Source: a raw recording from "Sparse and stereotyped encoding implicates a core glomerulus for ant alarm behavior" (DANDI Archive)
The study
The authors image odour-evoked calcium responses in the antennal lobe, the brain's first smell centre, of living clonal raider ants (Ooceraea biroi), and ask how alarm pheromones are represented across its glomeruli and how alike this is between individuals.

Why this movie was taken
It is a negative control, paraffin oil alone, in a collection of unilateral recordings with alarm pheromones. The ant is a clonal line B worker, 97-104 days into adulthood, expressing GCaMP6s in olfactory sensory neurons (ObirOrco-QF2, 15xQUAS-GCaMP6s; also ie1-DsRed); their axons brighten as calcium rises. Right antennal lobe, two-photon; up is lateral, right is anterior, though the picture may be rotated or mirrored. Left panel: fluorescence, dim planes brightened. Right panel: largest rise over the first two volumes, black (0% or less) to white (+187%); falls are not shown, and tissue movement or depth drift can cause speckle, patches or bright edges. Maximum projection of 8 of 33 planes, 15 µm apart, depths 35-140 µm; sideways movement cancelled, bleaching not corrected. 40 volumes, about 1.2 s apart, 0 to 47.18 s; oil given 2.3 to 7.3 s. Pixels 0.385 µm. Not selected for what it shows; may be uneventful.

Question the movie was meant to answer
Does fluorescence in the antennal lobe change when the carrier oil alone is given, and if so, when and where?

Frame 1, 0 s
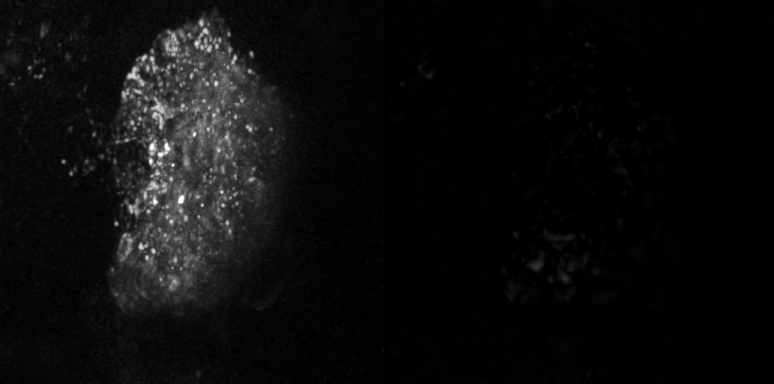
The right antennal lobe of this worker is at rest, with no stimulus for another two seconds. Axons of Orco-expressing olfactory sensory neurons run in from the antenna and end in glomeruli, about 500 per lobe in this species (PMC11265976). Neurons using the same receptor are thought to converge on the same glomerulus, where they synapse onto projection neurons and local interneurons. When an odour opens the receptor channels, spikes reach the terminals and calcium enters, so GCaMP6s brightens in the matching glomeruli. GCaMP6s reports sensory input here, not the lobe's output.

The resting reporter outlines the lobe as diffuse, faintly textured neuropil, with individual glomeruli hard to separate because eight depths are collapsed together. Many compact bright spots stud it, densest along the presumed posterior and lateral edges; they could be reporter-rich axon swellings, aggregates or autofluorescent granules, and their brightness alone does not mean activity. A beaded, branching process, perhaps stray labelled axons, extends about 20 µm beyond the posterior edge and is a useful landmark for depth.

The change map is nearly black, with weak patches toward the presumed medial end. Since this volume belongs to its own baseline, the darkness is partly built in, and those patches are probably spontaneous fluctuation or slight movement. The oil will test whether solvent vapour, or the delivery itself, drives these axons without pheromone.

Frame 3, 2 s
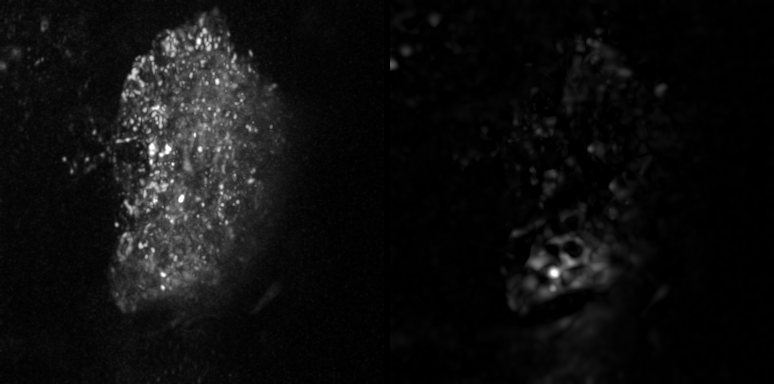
The brain shifts as oil delivery starts, so the tissue now sampled at the presumed medial end of the lobe differs from the baseline. It was probably moving already: across the lobe, the two volumes before the oil differ from each other about as much as this one differs from either, and their change map is dark partly because they define the baseline. The map now shows a patchy mesh of rises at the medial end around dark holes, with weaker patches elsewhere. Its strongest point matches a compact spot newly visible in the fluorescence, resembling the resting granules, which probably moved into a sampled plane. The medial border has also drawn inward by about 2 µm, leaving a dark band, and structures outside the lobe change too. Coordinated changes inside and outside the neuropil fit displacement, including in depth, better than receptor-driven calcium entry.

Timing points the same way. In this ant's recording with 4-methyl-3-heptanone, the first glomerulus brightened about 2.5 s after the valve opened, so a rise within the first second or so is probably too early for a smell.

The cause is not visible; the ant may have reacted to the puff, or muscle or gut movement may have pushed the brain. No glomerulus stands out convincingly.

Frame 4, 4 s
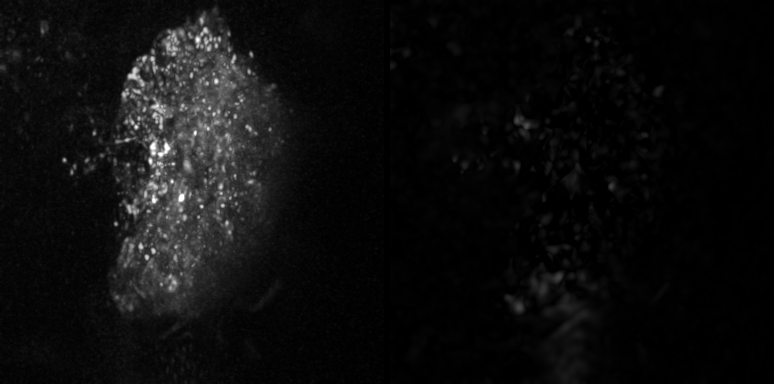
The medial end of the lobe is resettling toward its baseline position while the oil is still flowing, which strengthens the case that the earlier rise was tissue displacement. Most of the patchy mesh has faded from the change map. The compact spot that gave its strongest point has gone from the fluorescence, while other granules now show nearby, as expected if neighbouring tissue slips in and out of the sampled depths. GCaMP6s could dim over such an interval after a brief burst of calcium, but that would not explain this exchange of granules.

The return looks incomplete. Weak patches remain at the medial end in a different arrangement, and a faint, streaked rise extends beyond the lobe's border, where antennal-lobe sensory terminals are not expected. Elsewhere the rises are small and scattered. No glomerulus-sized region brightens steadily with the oil, so receptor-driven input, if present, is too weak to separate from residual movement.

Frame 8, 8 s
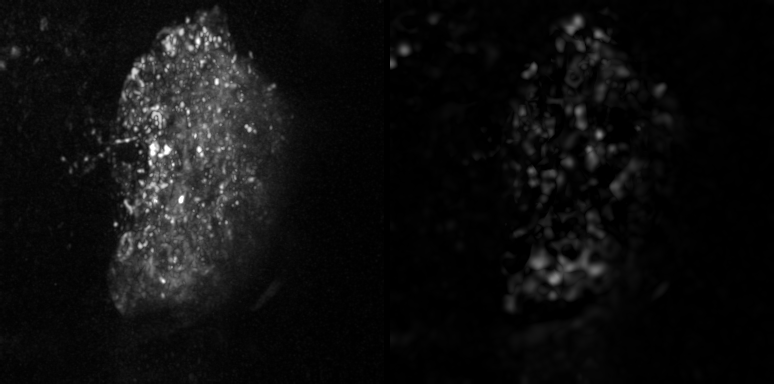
The brain has not settled. After the quieter volume at 4 s, the lobe moves again through the rest of the oil and beyond it. A bright streak along the medial border lasts one volume, at 5 s, most likely border tissue passing through a sampled plane, and a compact spot well outside the lobe appears for one volume at 7 s. By 8 s, about a second after delivery ends, a mesh of rises around dark holes again fills the medial end, much as it did at oil onset. Its recurrence near both switches could mean that the change in airflow nudges the ant or makes it move, but two coincidences prove little.

Deeper inside the lobe, three compact patches emerge at 5 to 6 s, while the oil flows, and hold their positions through 7 s, with rises of roughly 25 to 50%. This is about when a pheromone first drives this ant's glomeruli in another trial, so a carrier response has to be considered. However, the strongest patch coincides with a granule that appears in the fluorescence within one volume and is joined by a second, and another coincides with a short row of new granules. Those two are more likely tissue entering a sampled plane. The third, nearer the medial end, is smooth and matches no obvious granule, so weak calcium entry into sensory terminals remains possible there. By 8 s it is already weakening.

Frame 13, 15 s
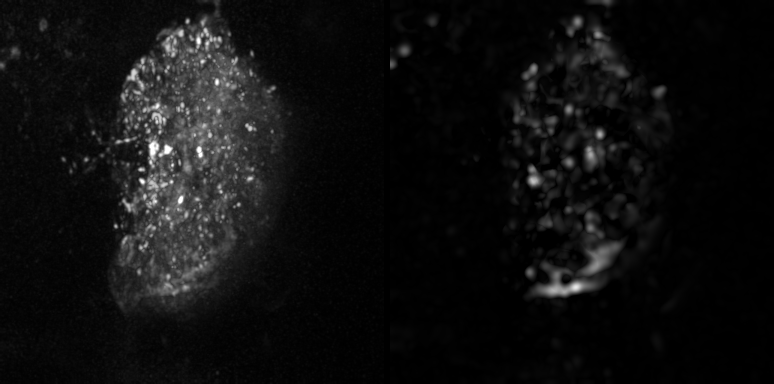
The brain keeps shifting well after the oil has gone, and the sensory axons still show no clear carrier-driven response. At 10 s the granule that gave the strongest rise at 2 s lights up again at the medial end with a neighbour, alongside a streaked rise beyond the lobe, then vanishes by the next volume, as expected of tissue crossing a sampled plane. The medial mesh then fades. A posterior interior patch, with a faint ring of rises beside it, is strong from 10 to 12 s, nearly disappears at 13 s, and the patch alone returns in place at 15 s, which suits tissue alternating between positions better than GCaMP6s calcium kinetics.

At 15 s a continuous crescent brightens along the medial and anterior border, while an elongated structure just outside dims and tissue just beyond the lateral tip appears. The border's outline hardly moves, so it has probably been brought into a sampled depth.

Two of the mid-lobe patches that arose during the oil strengthen at 13 s as their surroundings quieten, and persist at 15 s. The larger had broken into streaks at 10 to 12 s and is compact again as the lobe returns close to its 8 s position. Following position in this way suits displaced tissue better than a lasting response to the oil.

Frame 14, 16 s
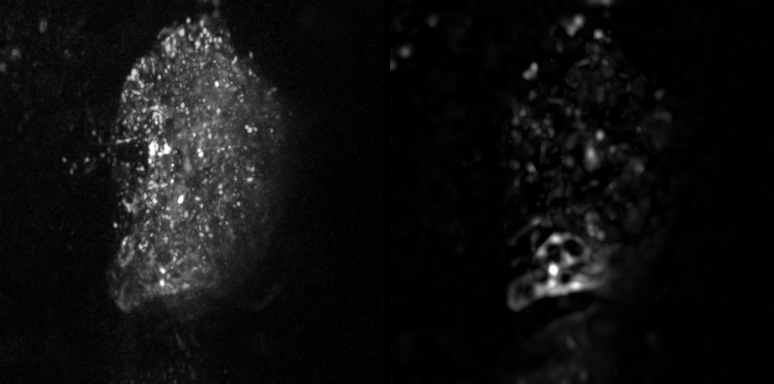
The medial end of the lobe shifts again within one volume, about 9 s after the oil ended, so these disturbances do not need a valve switch. That weakens my earlier idea that airflow changes trigger them; the ant's own movements now look likelier.

The crescent at 15 s has given way to a strong mesh of rises around dark holes, joined to a bright band along the medial border. The rings might be edges of glomeruli displaced from their baseline positions, with the holes marking tissue that did not rise. The strongest point coincides with a granule newly bright in the fluorescence, and faint tissue beyond the border, outside the lobe, rises too. Calcium entry into sensory terminals would explain neither.

The posterior interior patch has faded again, while the mid-lobe patches hold their place through this shift. That stability keeps weak spontaneous activity possible there, though lasting depth drift would look similar.

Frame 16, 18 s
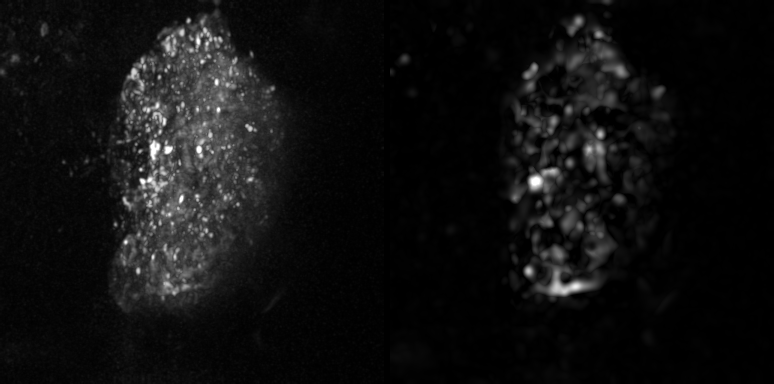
The lobe holds its displaced position through 17 s, then moves into a different one by 18 s, more than ten seconds after the oil ended. The ring-like medial mesh and the faint rise beyond the border persist for a volume and then go together, along with the granule that gave the strongest point. A narrower band remains along the medial border. As the mesh goes, small rises spread through most of the lobe, and a cluster of granules brightens in the posterior interior, where the earlier patch came and went.

A slower change begins too. The beaded process beyond the posterior edge, steady since the start, dims over both volumes and has lost about half its brightness by 18 s. It lies outside the neuropil and fades without flickering, so part of the lobe's surroundings is probably sliding out of the sampled depths while the rest shifts back and forth.

Spontaneous firing across many sensory axons could raise calcium widely, but it would not exchange granules at both ends or remove that process, so a shift in depth is likelier. The larger mid-lobe patch splits again into two parallel streaks, as at 10 to 12 s, while its small neighbour stays put. This recurring change of shape weakens the case for steady activity in one glomerulus there.

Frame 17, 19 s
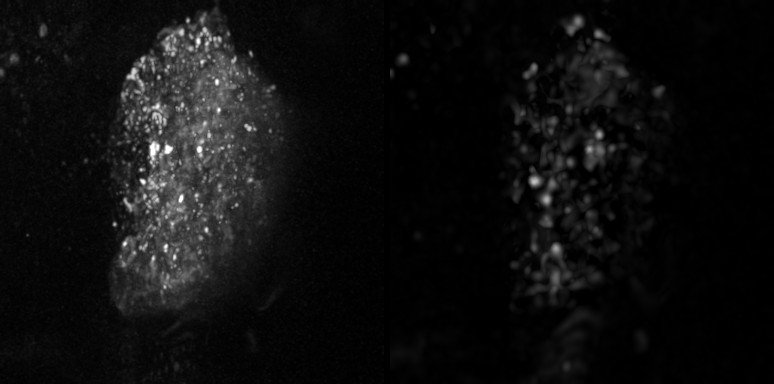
The lobe changes position again, by a smaller step, partly reversing the last shift, with the oil off for about 12 s. The bright band along the medial border vanishes and a dimmer, branching pattern of rises takes its place. Faint curved streaks reappear beyond the border, in both the fluorescence and the change map, where no Orco sensory terminals are expected. Tissue outside the lobe is probably re-entering the sampled depths as the medial end moves.

The small rises that had spread through the lobe largely fade together. GCaMP6s decay could contribute, but in the posterior interior the brightest granule dims while another beside it brightens, again favouring a change in depth. The beaded process beyond the posterior edge keeps fading and is now barely visible. It does not recover with the partial reversal, so a one-way drift in depth seems to run beneath the back-and-forth movement.

The larger mid-lobe patch shortens from two streaks into a compact cluster, and its small neighbour stays put. Spots outside the lobe, beyond its posterior-lateral edge, persist just as steadily, so lasting depth drift could explain both without sensory firing.

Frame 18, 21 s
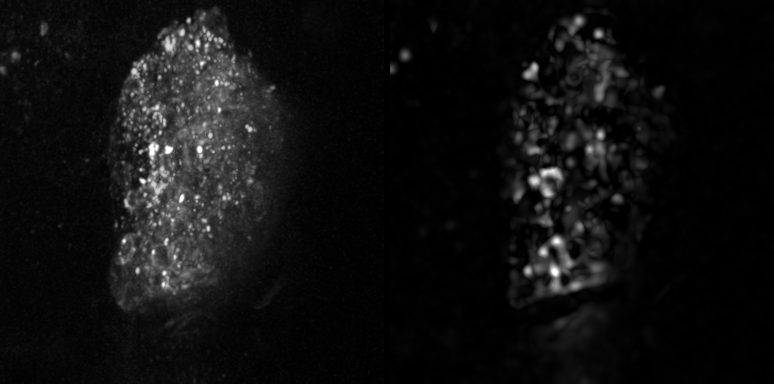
The lobe shifts again, more than 13 s after the oil ended, and the sensory axons still show no clear carrier-driven response. The medial border draws inward by about 2 µm: its bright band returns, now with a sharp dark strip just outside it, while the curved streaks beyond remain. Behind the band, the strong mesh around dark holes reappears, its strongest point once more at the granule that lit up at 2, 10 and 16 to 17 s, and small rises spread through the lobe, partly as at 18 s. The tissue is probably moving among a few recurring positions, as ongoing body or muscle movement might cause. The beaded process beyond the posterior edge has almost gone, so not all of the displacement is being undone.

In the posterior interior, two neighbouring spots give way to a bright, incomplete ring, the place where a fainter ring showed at 10 to 12 s. Its size might suit a glomerulus, and calcium entry there is possible. However, its centre stays dark, and granules brighten at the same place in the fluorescence as others change at the medial end, so displaced tissue explains it better.

The larger mid-lobe cluster lengthens again into streaks while its small neighbour stays put. Its shape therefore varies with the lobe's position, further weakening the case for activity in one glomerulus.

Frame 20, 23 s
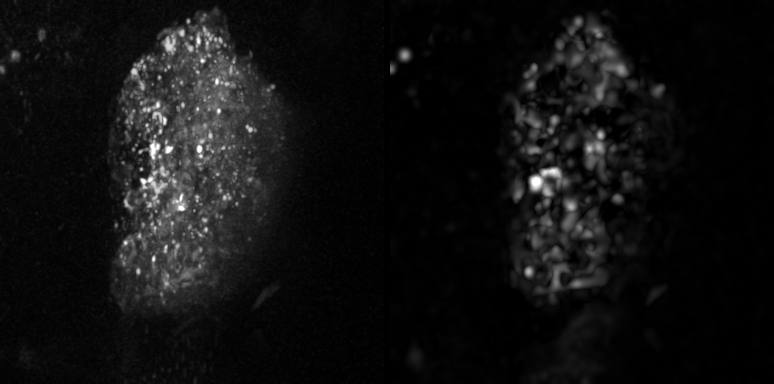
The lobe holds its position through 22 s, then slips into another by 23 s, nearly 16 s after the oil ended. The strong medial mesh breaks up together with the granule at its brightest point, leaving a weaker band and branches. Meanwhile small rises spread through the rest of the lobe, including its lateral end, much as at 18 s. Outside the lobe, the elongated structure brightens and the dark strip along the medial border fills in, so tissue without expected Orco terminals moves with the neuropil. A depth change therefore fits better than widespread sensory firing.

The posterior interior ring keeps its place but opens toward the medial side, while the spot beside it strengthens over both volumes, alongside bright granules in the fluorescence. Because this outlasts the shift, local calcium entry is not excluded, though gradual granule drift into focus is likelier. The mid-lobe cluster changes little, which adds no evidence of a delayed response to oil.

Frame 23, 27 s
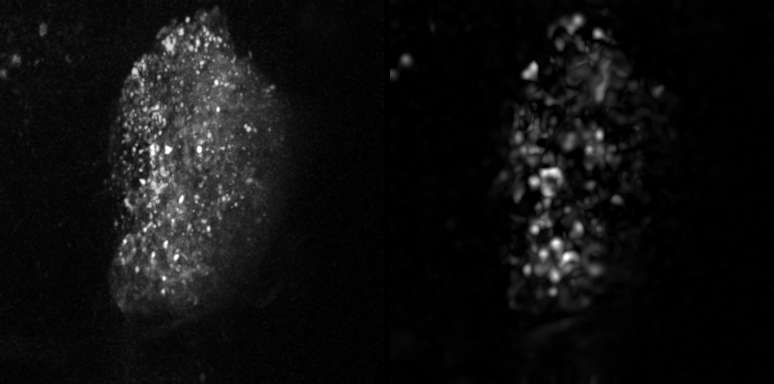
The lobe stays near its 23 s position through 25 s, with only modest changes at the medial end, then jumps by 27 s, about 19 s after the oil ended. The medial border band disappears and a cluster of compact rises appears just inside it, matched by newly bright granules in the fluorescence. Outside the lobe, the elongated structure, dimming since 24 s, fades further while a curved streak lies just beyond the border. Taken as a whole, the lobe now looks most like it did at 21 s, so it is probably revisiting a similar position.

In the posterior interior, the spot beside the ring peaks at 25 s and then drops sharply as the ring closes again. I had left calcium entry open there because the spot outlasted a shift, but its fall at the next one, with its neighbour changing the opposite way, makes displaced granules more likely.

The larger mid-lobe cluster also loses its streaks while its small neighbour stays put, again following lobe position. No delayed carrier response stands out in the sensory axons.

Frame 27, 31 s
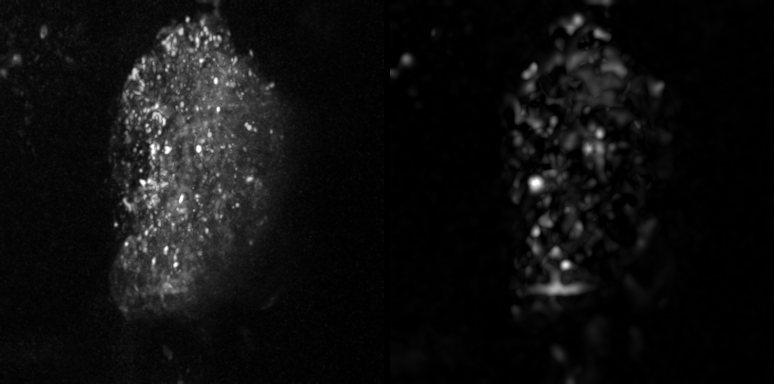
The lobe now swings away from one position and back, then jumps to another by 31 s, more than 23 s after the oil ended. At the medial end, the granule cluster smears into a broad patch and arc at 28 s, largely re-forms at 29 s, smears again at 30 s, then mostly disappears. The lobe looks nearly the same at 27 and 29 s, but the two excursions, at 28 and 30 s, differ from each other. The curved streaks outside the lobe fade at 28 s and return at 29 s. A rhythmic body movement sampled only every 1.2 s could produce such returns, but so could irregular movement around a resting position, and its source is not visible.

At 31 s a straight band with a short stem crosses the medial end, probably tissue moving during the scan or border tissue entering a sampled plane. In the same volume the posterior interior ring nearly vanishes while the spot beside it stays bright. GCaMP6s decay could dim a glomerulus, but such an abrupt loss alongside the jump fits displacement better. The mid-lobe streaks return at 28 s and outlast this jump, so they follow lobe position less closely than I suggested.

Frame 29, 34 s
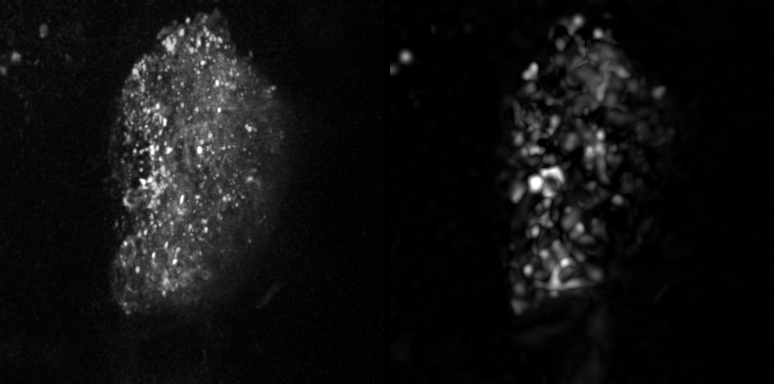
The lobe slides gradually over these two volumes instead of jumping, about 27 s after the oil ended. The straight medial band and its stem persist through 34 s while branches and compact rises fill in behind them, so my suggestion of tissue moving during the scan now looks unlikely; border tissue brought into a sampled plane fits better.

In the posterior interior, the ring returns in the same place, partial at 33 s and strong by 34 s, while its neighbouring spot stays bright. A climb over two volumes could suit calcium entry reported by GCaMP6s. However, small rises strengthen through much of the lobe at the same time, nearby granules change in the fluorescence, and the elongated structure outside the lobe brightens at 33 s, so drift through depth remains likelier.

The mid-lobe streaks and their small neighbour keep their places but strengthen by about a third, in step with the rest of the lobe rather than on their own. The spots beyond the posterior-lateral edge barely change. No delayed response to the oil emerges in the sensory axons.

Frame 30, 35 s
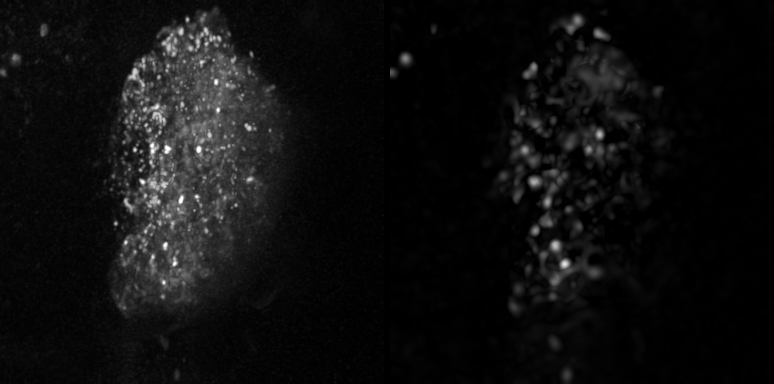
The lobe jumps again within one volume, about 28 s after the oil ended, ending the gradual slide. The medial band and its stem vanish, leaving weak branches and two strong compact rises that coincide with granules bright in the fluorescence. As a whole the lobe now resembles its state at 31 and 19 s. Beyond the medial border, two small spots appear in both panels, as similar ones have done briefly at several earlier moments, while the elongated structure outside the lobe fades, so tissue without expected Orco terminals changes at the same moment.

In the posterior interior, the ring collapses to faint fragments and its neighbouring spot dims sharply. Falling calcium could dim GCaMP6s, but so abrupt a loss, alongside granule exchange, reinforces displacement over the slow calcium rise I kept open at 34 s.

The mid-lobe streaks shrink to compact spots, as at 19 and 27 s, so their dependence on lobe position is stronger than I allowed at 31 s. A diffuse rise near the lateral end, present on and off since 6 s, also weakens by about a third, so it follows the whole-lobe change and gives no evidence of a delayed carrier response.

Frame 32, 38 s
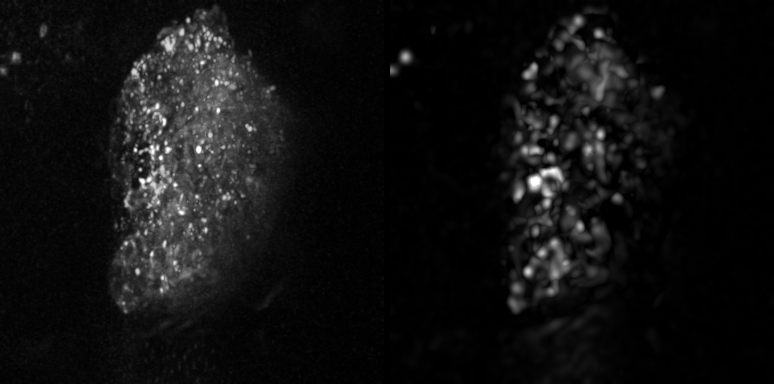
The lobe moves back over two volumes in small steps, about 30 s after the oil ended. A bright band crosses the medial border for one volume, then gives way to a mesh of rises behind it. Outside the lobe, the two small spots are still there at 36 s but gone by 38 s, while curved streaks return and the elongated structure brightens slightly, so tissue without expected Orco terminals is again moving with the neuropil.

In the posterior interior, the ring and its neighbouring spot rebound together at 36 s and strengthen at 38 s, with bright granules there in the fluorescence. They also fell together at 35 s, so the opposite changes I stressed at 27 s are not a consistent rule, and shared calcium entry is harder to exclude. However, the ring regains nearly its 34 s form with a dark centre, the mid-lobe streaks lengthen with it, and the whole lobe comes back to resemble its 34 s state, which better suits the lobe revisiting a depth. A delayed carrier response remains unsupported.

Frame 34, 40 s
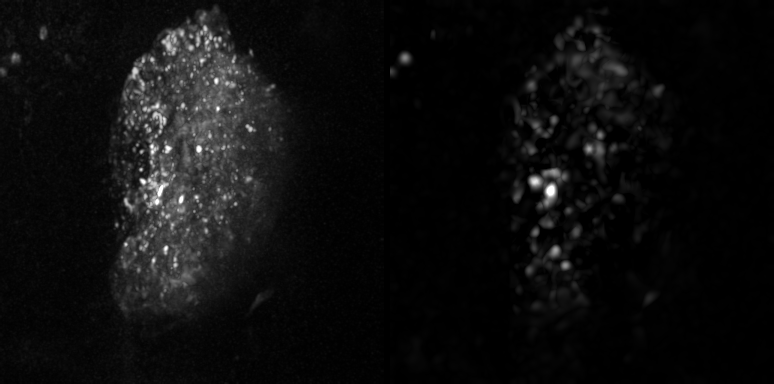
The lobe stays near its 38 s position at 39 s, then jumps by 40 s, about 33 s after the oil ended. At 39 s a band forms along the medial border while the curved streaks outside fade. By 40 s the band and mesh are gone and small rises have faded through most of the lobe, leaving compact medial rises much like those at 35 s. However, the elongated structure outside brightens this time instead of fading, so the lobe is not simply returning to that position.

In the posterior interior, the ring's dark centre begins to fill at 39 s, and by 40 s a spot there is the strongest rise, while the ring and neighbouring spot weaken. Local calcium entry could brighten sensory terminals, but the spot matches an elongated bright granule in the fluorescence, so a granule entering a sampled plane is likelier.

The mid-lobe streaks shorten again with the jump. No delayed carrier response is evident.

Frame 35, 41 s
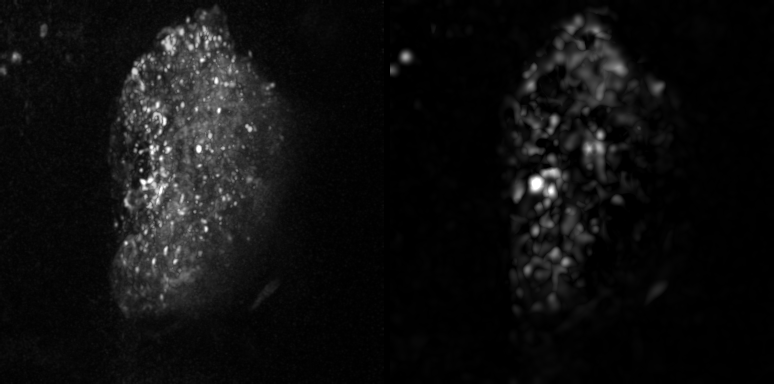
The lobe shifts again within one volume, about 34 s after the oil ended, and the newly sampled tissue again produces widespread small rises, as at 18, 23 and 34 s. At the medial end, the few compact rises give way to a crowded network, with granules changing there in the fluorescence.

In the posterior interior, the spot within the ring shrinks and dims as the elongated granule matching it becomes less distinct. The neighbouring spot becomes the strongest rise, alongside bright granules. This exchange supports the idea that granules are crossing the sampled planes; one calcium rise shared by both spots would not produce it.

The diffuse rise toward the lateral end also strengthens. Its smoother texture could suit calcium in many sensory terminals, but it grows with the whole-lobe change, so depth shift remains likelier. The mid-lobe cluster lengthens into two parallel streaks again, following lobe position. No distinct carrier response emerges.

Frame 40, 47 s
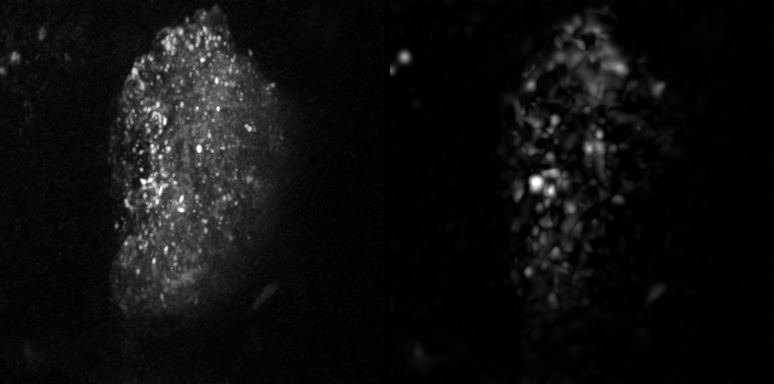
The lobe goes on shifting until the recording ends, about 40 s after the oil stopped, but now in smaller steps around the position it reached at 40 to 41 s, and its sensory axons never show a distinct carrier response. In the posterior interior, the spot within the ring becomes the strongest rise at 42 s, then the neighbouring spot regains the lead by 44 s, as expected if granules alternate in the sampled planes. Small rises strengthen across the lobe at 45 s and weaken a volume later, while curved streaks reach beyond the medial border at 44 to 45 s and the elongated structure outside fades, returning by 47 s.

At 46 s the straight medial band with its stem reappears, as at 31 s, and is gone by 47 s. Its recurrence supports border tissue revisiting a sampled depth. The mid-lobe streaks persist, as do spots outside the lobe, and the beaded process lost from beyond the posterior edge around 17 to 23 s has not come back, consistent with lasting depth drift.

Fluorescence therefore changes during and long after the oil, mostly medially and in the posterior interior, but probably through movement that had begun before the oil arrived. A weak response to oil or airflow could still be hidden beneath it.

